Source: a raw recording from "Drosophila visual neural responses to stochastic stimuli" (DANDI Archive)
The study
The authors change ion channel expression in single cell types of the fly motion-detection circuit and image direction-selective T4 (light edges) and T5 (dark edges) neurons during visual stimulation, to ask how input timing relates to speed tuning. Tm3 is an excitatory input to T4.

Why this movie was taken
It is one of many recordings across genotypes. This living female carries RNAi against the potassium channel slowpoke in Tm3 (T4T5_GC6f_Tm3_SloRNAi). Two-photon imaging (930 nm) of the optic lobe; GCaMP6f in T4/T5 brightens as calcium rises. Left: fluorescence, fixed contrast. Right: dF/F against each pixel's 25th percentile in this clip, -28.9% (black) to +355% (white), dim pixels damped. Raw frames 1-780 of 12762, 4 averaged per frame: 195 frames, 0-59.69 s at the stated 13 Hz (a 3 Hz header entry is taken as an error). Smoothed 1 px, enlarged 2x; scale not recorded; view may be rotated or mirrored. Stored frames appear already motion-corrected, so black margins and jumps are possible; bleaching is uncorrected. Stimulus content and times are not stored; horizontal stripes or uniform background flicker are probably stray stimulus light.

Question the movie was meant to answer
Does fluorescence in the T4/T5 neurons change during the session, and if so where, when and how strongly?

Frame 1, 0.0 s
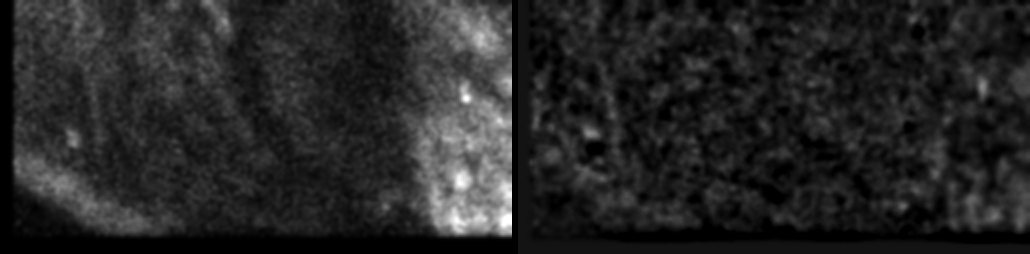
T4 and T5 neurons compute motion direction in the fly's optic lobe. T4 dendrites in the innermost medulla layer compare inputs about light edges, including excitation from Tm3, while T5 dendrites in the lobula do the same for dark edges. Both send axons to the lobula plate, whose four layers each carry one preferred direction [PMC6338461]. Motion in that direction depolarizes the cells, calcium enters, and GCaMP6f brightens. Slowpoke is a calcium-activated potassium channel, and its loss broadens action potentials in fly neurons [PMC3628981], so knocking it down in Tm3 could prolong or reshape one input to T4 and so shift its speed tuning. Tm3 itself is not imaged, and T5 should be affected less directly.

The T4/T5 cells here are close to resting calcium: dF/F is low and speckled nearly everywhere, with only slight elevation in a small streak and along the lower part of the brightest tissue. That dense mass, with rounded darker profiles in a bright mesh, is probably T4/T5 cell bodies, which lie in the cortex behind the lobula plate [PMC6338461]. The dim tissue beside it would then be lobula plate, and the curved band at the opposite corner a dendritic layer such as that of T4 in the medulla. Faint strands between them may be neurites. Raw brightness mixes indicator amount and resting calcium, so it does not by itself indicate activity.

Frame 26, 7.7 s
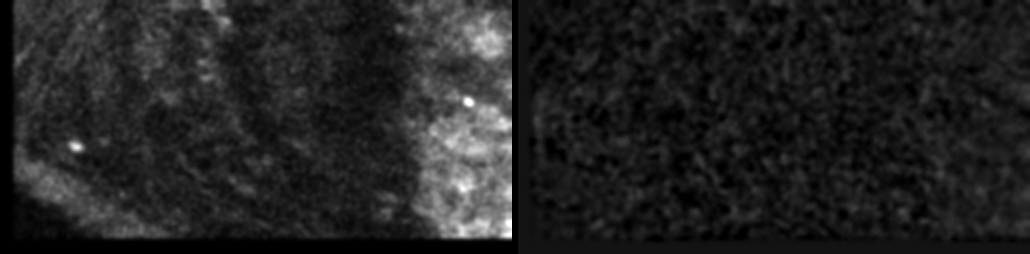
The T4/T5 neurons stay near resting calcium. The dense, soma-like mass dims only slightly, and no patch or layer in the dim tissue rises and decays as a GCaMP6f response would. The slight elevation I noted at 0 s looks more like tissue displacement than activity, because the whole view shifts sideways in the first second. The punctum near the curved band goes on brightening for about 5 s, nearly doubling, and then holds steady, so it is probably a varicosity or neurite settling into the imaging plane. A few fine streaks stay slightly raised until about 4 s, probably for the same reason.

T4 and T5 are known to be fairly quiet without motion in their preferred direction. Signal outside the tissue, which probably reports stray stimulus light, is also low and flat, so the calm fits a dark or static screen. Slowpoke knockdown in Tm3 produces no obvious spontaneous T4/T5 activity here, though altered Tm3 timing might emerge only when a stimulus drives it.

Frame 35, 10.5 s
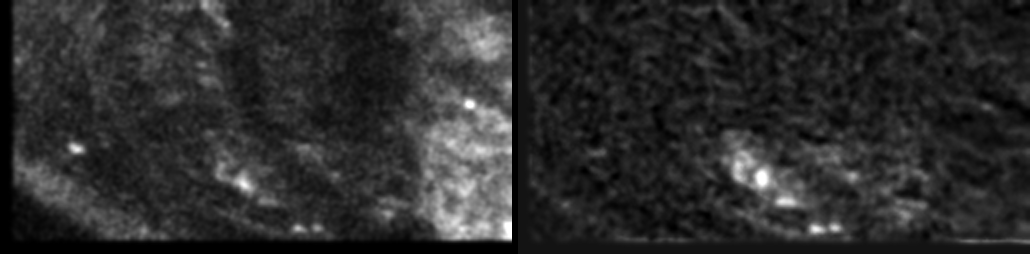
T4/T5 processes now show their first convincing calcium responses, in the dim tissue between the dense mass and the curved band. A small cluster beside the mass rises by 8.6 s, weakens near 9.5 s and partly recovers by 9.8 s, when a second group farther from the mass joins. By 10.2 s both groups are strong, and by 10.5 s the second has spread farther along, with one spot near the top of the dF/F scale. These sites light up in succession, so a moving stimulus is probably crossing neighbouring receptive fields in the retinotopic array. Signal outside the tissue also starts to climb from about 8 s. That is probably stray light from a brightening screen, so the stimulus may be a light edge, the kind T4 responds to.

Slight tissue movement at 10.5 s explains the fine ripples and bright border, but not such large, local rises. The dense mass stays nearly flat, as expected if it holds cell bodies rather than the driven processes; the dim tissue is then the better candidate for lobula plate terminals. Nothing here can be attributed to slowpoke loss in Tm3, since an unmanipulated control fly from the same dataset begins responding within about 3 s of this time.

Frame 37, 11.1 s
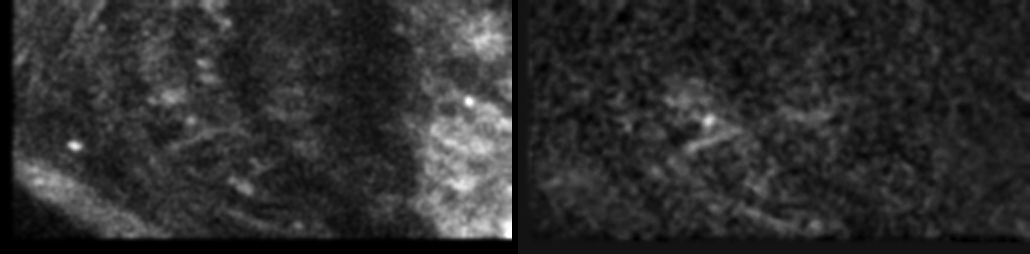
The T4/T5 response moves on to neighbouring processes while the strong patch of 10.5 s dies down. By 10.8 s its brightest spot has lost most of its signal, and adjacent processes farther from the dense mass have risen. By 11.1 s activity is weaker and sits farther along again, in a punctum and a thin, probably axonal or dendritic, process. Sites nearer the mass shift in roughly the same direction, as two parallel bands, while a pair of puncta near the field's edge stays high to 10.8 s and then fades.

This handover strengthens the idea of an edge or bar sweeping across the retinotopic array: each cell is excited briefly, then calcium is cleared within a few tenths of a second, about as fast as GCaMP6f can report. The parallel bands may be two layers viewing the same part of visual space. Small tissue shifts could exaggerate the fading of single spots, but the dense mass stays flat, arguing against a global artefact.

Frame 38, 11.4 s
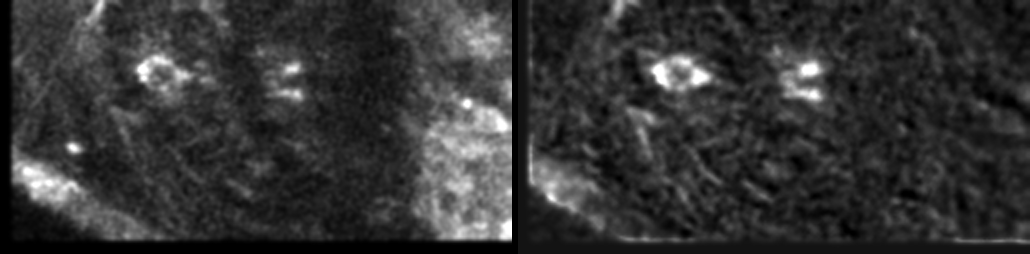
The T4/T5 response jumps farther along both bands and now includes the curved band. A ring of strong signal and a nearby pair of puncta appear within one frame, while the punctum and thin process active at 11.1 s fade. The end of the curved band farthest from the mass has more than doubled in brightness since 10.8 s, and fine strands light up between it and the dim tissue. If the curved band holds T4 dendrites and the dim tissue T4/T5 terminals, dendrites, connecting neurites and axons are being driven together as an edge reaches this part of visual space. The ring could be several boutons around an unlabelled profile, or a cell body with a dark nucleus.

The tissue does slip slightly within the plane, which explains fine ripples, and a small change in depth cannot be excluded. It is a poor explanation for the main signals, because the compact punctum beside the band keeps its brightness and place to within that slip. The order along both bands continues what began at 10.5 s, so a light edge sweeping across the retinotopic array remains the better reading.

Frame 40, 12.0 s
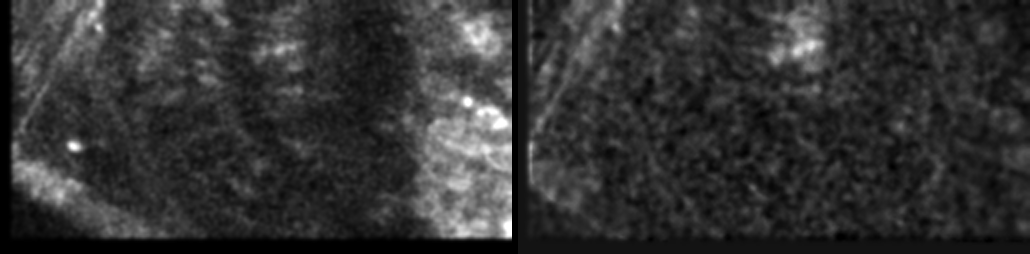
The T4/T5 response moves to the far end of both bands and fades in that order. At 11.7 s the lower side of the ring has dimmed while its upper arc stays bright in place and new puncta appear beyond it. In the band nearer the dense mass, the lower punctum weakens as neighbours farther along light up. By 12.0 s the ring's signal is almost gone, leaving a weaker, diffuse elevation in the band nearer the mass, toward its far end. Each site is probably excited briefly as an edge passes and then clears its calcium.

The curved band loses most of its extra signal in the same half second, while a long strand above it brightens. This suggests that T4 dendrites and the neurites running from them take part in the sweep. Because the ring broke up piece by piece, it was probably several processes rather than one cell body. Profiles at the upper edge of the dense mass now brighten too, so some cell bodies may be following their processes with a delay. Signal outside the tissue has roughly doubled since 8 s and levels off, as if the screen is now fully lit. Fine ripples show that small tissue slips continue without reproducing this order.

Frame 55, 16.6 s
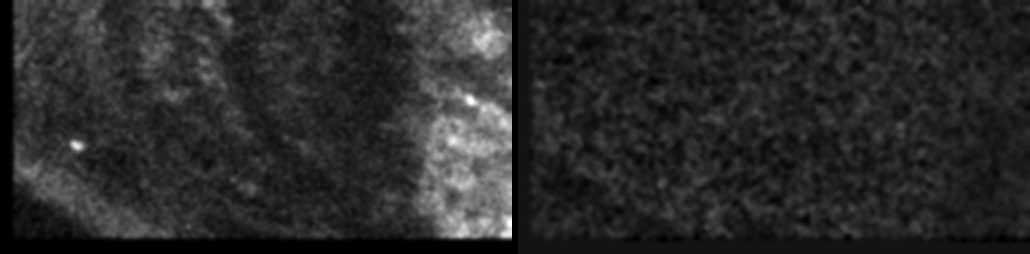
The T4/T5 processes are back at resting calcium by 12.9 s and stay there to 16.6 s. The last active patch fades at the far end of the band nearer the dense mass, and the oblique strands above the curved band fade with it. Nothing in the bands then rises above the dF/F speckle. This is quick enough for ordinary calcium clearance and GCaMP6f decay in thin processes.

The cell bodies are slower. A round profile above the dense mass peaks near 12.6 s, about a third above its earlier level, and takes a further 2-3 s to decline, and the mass itself is raised by about 10% before it also falls. This suggests that calcium reaches the somata late and clears slowly, as their larger volume would favour. The mass shows rounded dark profiles within a bright mesh, favouring packed cell bodies whose nuclei contain little GCaMP6f.

Signal outside the tissue stays high and steady, so the screen is probably still lit but no longer changing. T4/T5 cells fall silent although the light remains, as expected of neurons that answer moving edges more than steady brightness.

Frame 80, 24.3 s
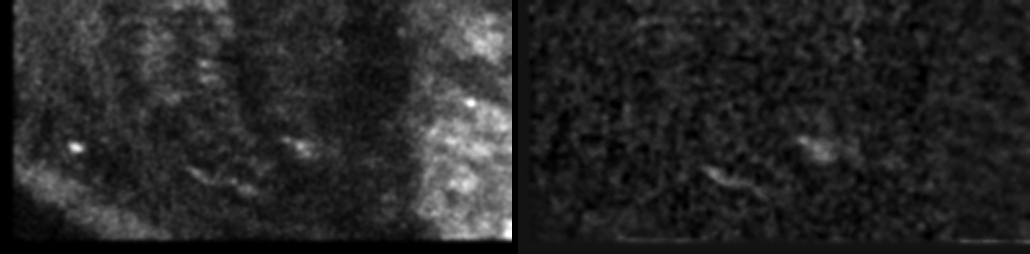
T4/T5 neurons respond again after at least 7 s of quiet, in an orderly march along two bands with the tissue nearly still. A thin process brightens weakly from 20.9 s, and by 21.8 s a pair of puncta lights up at the mass end of the band on the curved-band side. At 22.5 s a compact site a little farther along goes off the top of the dF/F scale, the strongest response so far in this bout. By 23.1 s the puncta have faded and clusters farther from the mass are active in both bands. The front is weak and still moving outward at 23.7 s. A patch and a thin process about midway outlast it, more weakly, to 24.3 s.

The punctum beside the curved band holds its place and the dense mass barely changes, so calcium entry explains these local rises better than displacement. Activity runs the same way as in the first bout, which fits an edge crossing visual space in the same direction.

This time the curved band stays flat, and signal outside the tissue falls rather than rises. The edge is therefore probably dark, driving T5 while T4 dendrites stay quiet. The bout begins about 12-13 s after the first, suggesting alternating light and dark edges.

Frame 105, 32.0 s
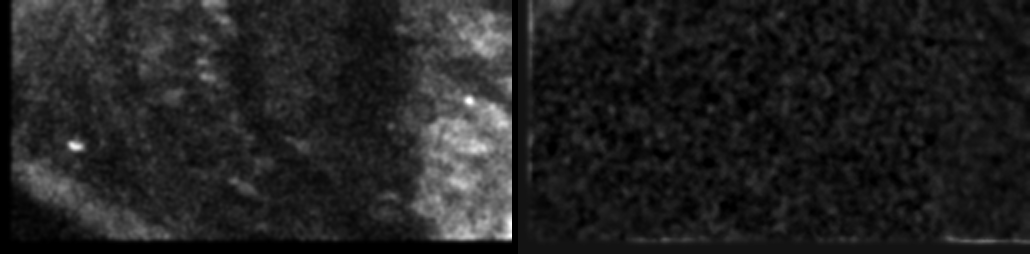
The T4/T5 processes return to resting calcium and stay there, ending a second bout of about 3-4 s, similar to the first. The patch and thin process still active at 24.3 s are down to faint traces by 25.5 s and indistinguishable from background by 26.8 s. No process then rises clearly above the dF/F speckle through 32.0 s. One round, soma-like profile above the dense mass brightens slightly at about 25-27 s and then fades, perhaps a delayed cell-body response.

Parts of both active sites stay faintly visible at resting brightness, and the punctum beside the curved band holds its place. The processes therefore remain in the imaging plane while their calcium falls, which strengthens the case that this bout was real activity. Once excitation stops, pumps and exchangers probably clear the calcium and GCaMP6f releases it, all within about a second or two.

Signal outside the tissue is back at its starting level by about 26 s and stays flat, so the screen is probably dark again. Two short bouts, one as stray light rose and one as it fell, fit a light edge followed by a dark one. If so, a third should start at about 33-35 s. Slowpoke knockdown in Tm3 leaves no obvious lingering activity in T4/T5 processes, but without matched measurements its effect on response timing cannot be judged.

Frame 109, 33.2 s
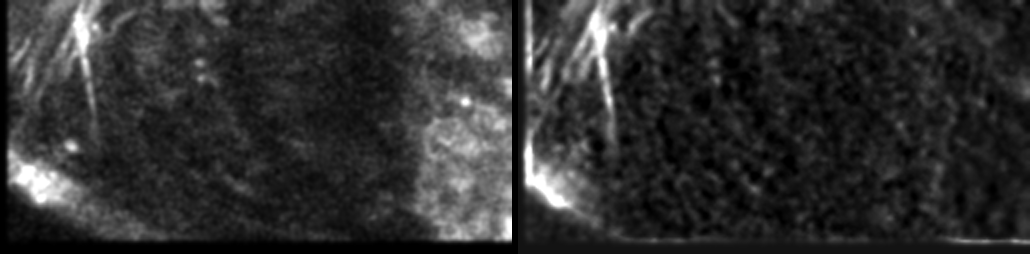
T4 cells are probably starting to respond again, first in their dendrites and neurites. Oblique strands above the curved band brighten at 32.3 s and multiply. By 32.9 s they converge on a node with a long thin branch, which sharpens by 33.2 s as the far end of the band reaches nearly three times its resting brightness. If the band is the medulla layer where T4 dendrites lie, the strands are probably T4 neurites running between medulla and lobula plate, filling with calcium as an edge enters their receptive fields. The same region brightened during the first bout and stayed flat in the second, which fits a light edge driving T4 but a dark one sparing it. Signal outside the tissue has begun to rise again, as expected from a brightening screen.

Tissue movement could add to this, since the view slips slightly sideways at 33.2 s. However, the neighbouring punctum keeps its normal brightness and the dense mass its texture, so a change in depth is unlikely to explain so large and local a rise.

The two response bands stay near rest until 33.2 s. The third bout has therefore begun on the input side, a little ahead of the 33-35 s I predicted.

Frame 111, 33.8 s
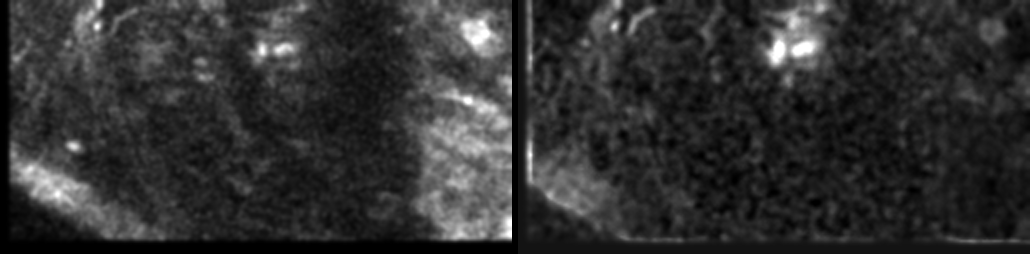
The T4/T5 response reaches the band nearer the dense mass, beginning at the end farthest along from where the first bout started. At 33.5 s a diffuse patch rises at that far end. By 33.8 s two compact sites a little deeper reach the top of the dF/F scale, with weaker signal around them. They are probably neighbouring axon terminals filling with calcium, and the inward spread fits an edge crossing adjacent receptive fields.

The node and long branch near the curved band fade, and the far end of the band dims from its peak, as expected if T4 neurites and dendrites are clearing calcium once the edge has passed their part of visual space. A part of the band nearer the dim tissue is still brightening, so activity is probably moving along the dendritic layer too. Two faint puncta near the response stay put without brightening, which argues against a shift in depth.

A round profile above the dense mass is now about 40-50% brighter than at 32 s, and a fibre along the mass brightens beside it. These are probably cell bodies and their neurites joining with a short delay. The bout falls close to the time I predicted, supporting a repeating stimulus.

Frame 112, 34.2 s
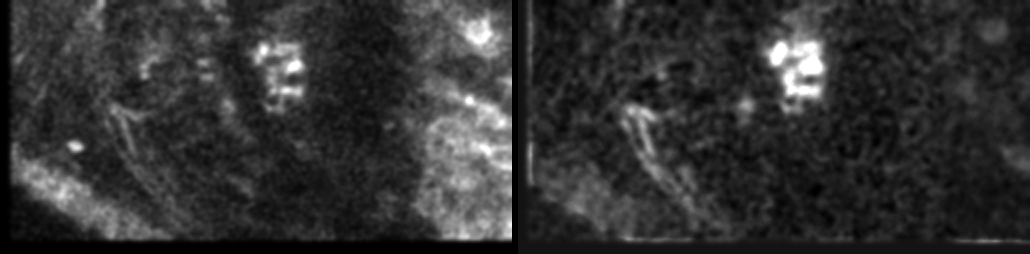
The T4/T5 response strengthens and spreads inward from the far end of the band nearer the dense mass, recruiting about half a dozen tightly packed sites within 0.4 s. The compact site on the curved-band side holds its place and stays near the top of the dF/F scale, a neighbour that was only faint at 33.8 s is now bright, and new sites light up beyond it while the diffuse patch at the far end weakens. These are probably boutons or fine branches of several neighbouring cells, recruited in order as an edge crosses adjacent receptive fields. One weak punctum also rises in the second band, so the other layer may be starting to respond.

Two long parallel strands appear between the curved band and the dim tissue just as the nearer part of that band reaches its peak. They are probably neurites of the T4 cells whose dendrites are now active, since they lie where weaker strands appeared in the first bout and light up in step with the band. Established sites and the resting puncta hold position, so calcium entry best explains the cluster.

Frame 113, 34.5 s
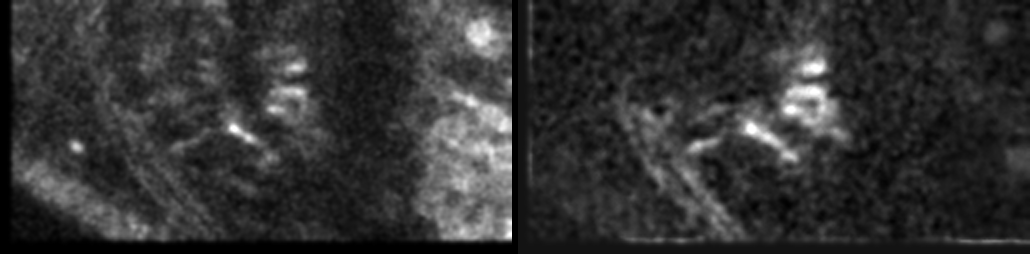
The T4/T5 response moves further inward and now clearly includes the second band. In the cluster, the sites nearest the far end are lost, two deeper ones hold their places but weaken, and the faint lowest punctum brightens as part of a ring. Just beyond the weak second-band punctum of 34.2 s, a process with a bright knob lights up along its length, and a fainter one appears toward the curved band. These look like a varicosity and its neurite, so calcium is probably rising along axons or dendrites as well as at boutons. Near-parallel progression in both bands supports an edge crossing shared visual space.

The compact site that held steady from 33.8 to 34.2 s now falls to about a quarter of its level within 0.3 s. Several neighbours fall by half to two-thirds in the same step, each in place, while new sites rise beyond them. Fast clearance in thin processes, followed closely by GCaMP6f, can explain this, and the unchanged resting puncta give no sign that the cluster left the imaging plane. The paired strands and the curved band fade over the same interval, so the T4 dendrites and neurites are probably quietening as well.

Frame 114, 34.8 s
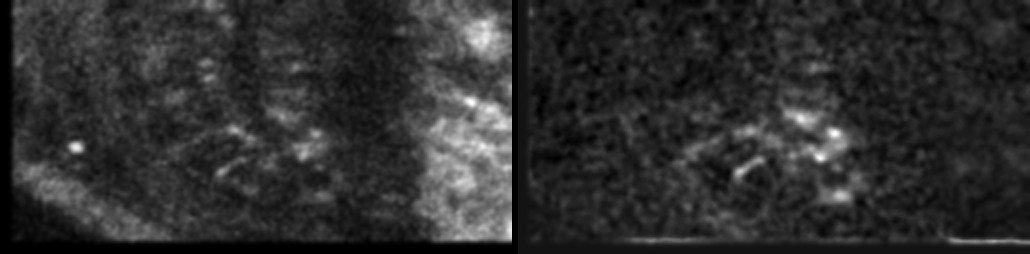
The T4/T5 response keeps travelling inward in both bands. In the band nearer the dense mass, the upper part of the ring collapses, while a site that was only faint just beyond it at 34.5 s brightens almost in place and new puncta rise farther in, including a patch deeper still. In the second band, the knobbed process fades at roughly its old position and a short thin process lights up beyond it. Each cell is probably excited briefly as an edge crosses its receptive field, then clears its calcium as the next cells are recruited.

The paired strands and the curved band are back near rest, so the T4 dendrites and neurites seem to have finished their response while activity in the bands continues. The edge has probably passed the part of visual space served by the dendrites in this section, and is still crossing the part served by the terminals. The round, soma-like profile above the dense mass is still bright, again lagging behind the thin processes. Continued inward recruitment with the tissue still is hard to explain by movement.

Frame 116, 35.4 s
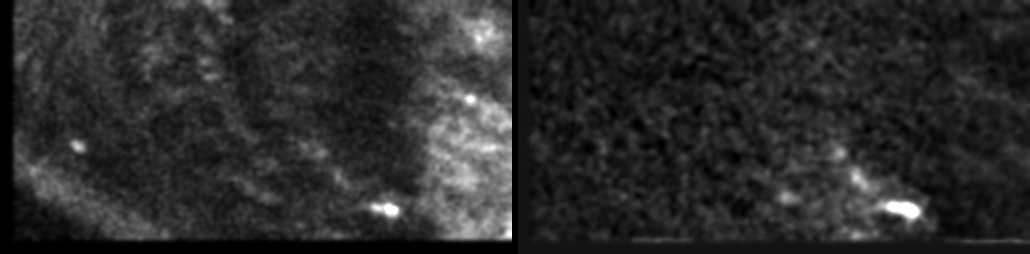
The T4/T5 response reaches the end of the band beside the dense mass, recruiting one site at a time. At 35.1 s the ring's remnants weaken and a compact punctum with a short tail lights up beyond them. By 35.4 s that punctum has faded in place to a moderate level, and an elongated site right beside the mass, only faintly raised before, goes off the top of the dF/F scale. It is probably a bouton or short neurite segment strongly driven by its preferred motion.

Steps of about 0.3 s are far too slow for voltage spreading along one neurite, so different cells are probably being excited in turn as an edge advances. Activity has swept the length of this band in about 2 s, in the direction opposite to the first two bouts. The second band has largely quietened: its thin processes are gone and one weak, deeper site remains.

The punctum beside the curved band holds position and no new strands appear there, so the abrupt rise beside the mass is best read as calcium entering a strongly excited process.

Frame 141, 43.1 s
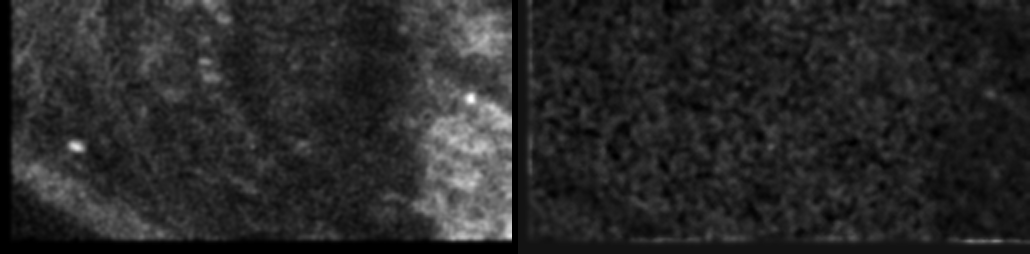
The T4/T5 neurons fall back to resting calcium, ending a third bout of about 3 s in the bands. By 36.6 s only the elongated site beside the dense mass, the last recruited, remains raised. It keeps its place and shape, falls by about 60% within a second of 35.4 s, and is gone by about 37.5 s. This fading in place favours calcium clearance and GCaMP6f decay. The round, soma-like profile above the mass also declines over a few seconds, so cell bodies again outlast most processes.

The cells then stay quiet through 43.1 s, with the punctum beside the curved band in place. Signal outside the tissue remains high, as it did after the first bout, so the screen is probably lit and unchanging.

Bouts in the bands have begun near 8.6, 21-22 and 33.5 s, so a cycle of 12-13 s is likely, probably set by the stimulus; the next should start near 46 s. Stray light rose with the first and third and fell with the second, so the next edge should be dark. No activity lingers in the processes, though without a matched comparison this says little about slowpoke loss in Tm3.

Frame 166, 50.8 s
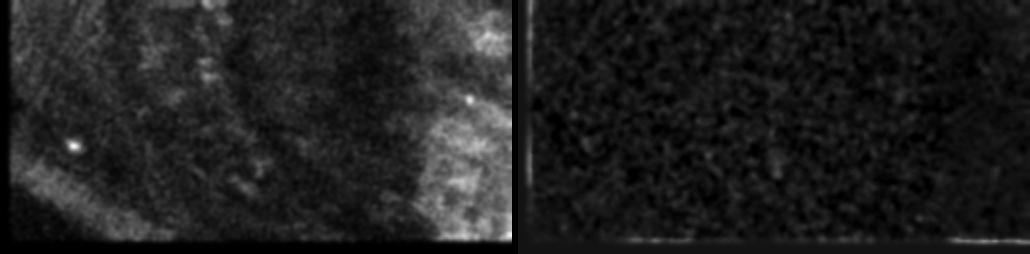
The T4/T5 neurons respond on schedule: a fourth bout begins at 46.2 s, matching the predicted 46 s, and sweeps along both bands toward the dense mass. At 46.2-46.5 s calcium rises at sites toward the far end of each band. By 46.8 s a joined pair and a neighbour about midway on the curved-band side are high, with weaker patches nearer the mass. At 47.1-47.4 s thin processes and compact sites farther in are active, some approaching the top of the dF/F scale. By 48.3 s only faint traces remain. Neighbouring terminals are probably excited in turn within about 1.5 s, as an edge crosses in the same direction as in the third bout. The faint spot at 50.8 s is too weak to call a response.

The curved band stays flat throughout, and signal outside the tissue falls between about 45 and 49 s. A dark edge driving T5 while T4 dendrites stay quiet fits both. Slight ripples at 47.1-47.4 s show a small slip, but the punctum beside the band stays compact and bright.

Four bouts spaced 12-13 s apart strongly suggest a repeating stimulus, with light and dark edges alternating; the next is due near 58-59 s. An unmanipulated control fly from the same dataset also responds near 45-47 s, so the timing is not an effect of slowpoke loss.

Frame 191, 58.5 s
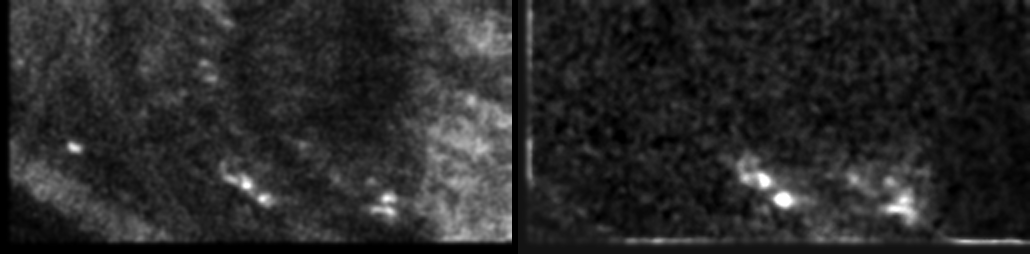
The T4/T5 neurons begin a fifth bout after resting through 56.3 s, and the band nearer the dense mass leads. A diffuse patch beside the mass rises weakly from 56.6 s, and by 57.2 s a faint compact site lies below it. By 58.5 s the patch has mostly faded, that site has brightened strongly almost in place with a close neighbour, and a cluster in the second band is high, one site near the top of the dF/F scale. These are probably neighbouring boutons or branches recruited as a stimulus moves across their receptive fields.

The curved band and the strands above it also rise slightly near 57.2 s, so T4 dendrites may be weakly engaged. The punctum beside the band barely moves, so calcium entry is likelier than displacement.

The first bout opened in the same way, with a weak cluster beside the mass about 1.5 s before the strong phase. Signal outside the tissue is rising again, as in the first and third bouts. Those began at 8.6 and, in the strands, at 32.3 s, so light-edge bouts return about every 24 s, with a dark-edge bout between. The early weak onset fits that cycle better than my estimate of 58-59 s.

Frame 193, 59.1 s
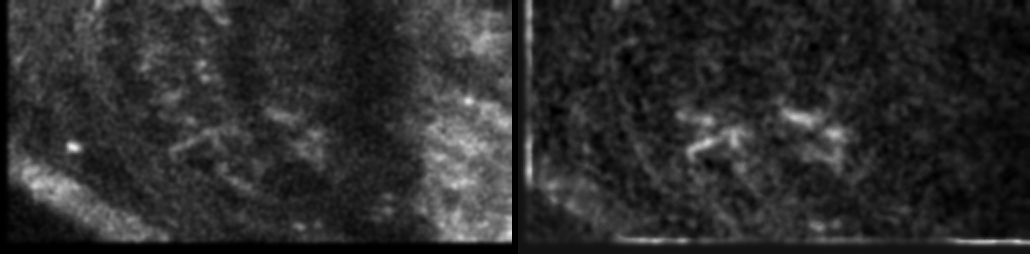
The T4/T5 response travels in step along both bands, away from the dense mass. At 58.8 s the brightest second-band sites of 58.5 s have fallen by about half while sites just beyond them light up. In the other band, the pair beside the mass weakens as a looped patch and a punctum rise farther on. By 59.1 s both fronts have moved on again, as a thin branching process and an elongated site, and most earlier sites are quiet. Neighbouring cells are probably excited briefly in turn as an edge crosses visual space viewed by both bands.

The third and fourth bouts ran toward the mass, so this order is reversed and matches the first two. Opposite sweeps could explain that. A single layer should favour one direction, so each band may mix layers or carry weaker non-preferred responses.

At 59.1 s the curved band brightens by more than half and faint strands appear beside it, while its punctum holds still. T4 dendrites are probably joining, as they did partway through the first bout, when stray light was also rising.

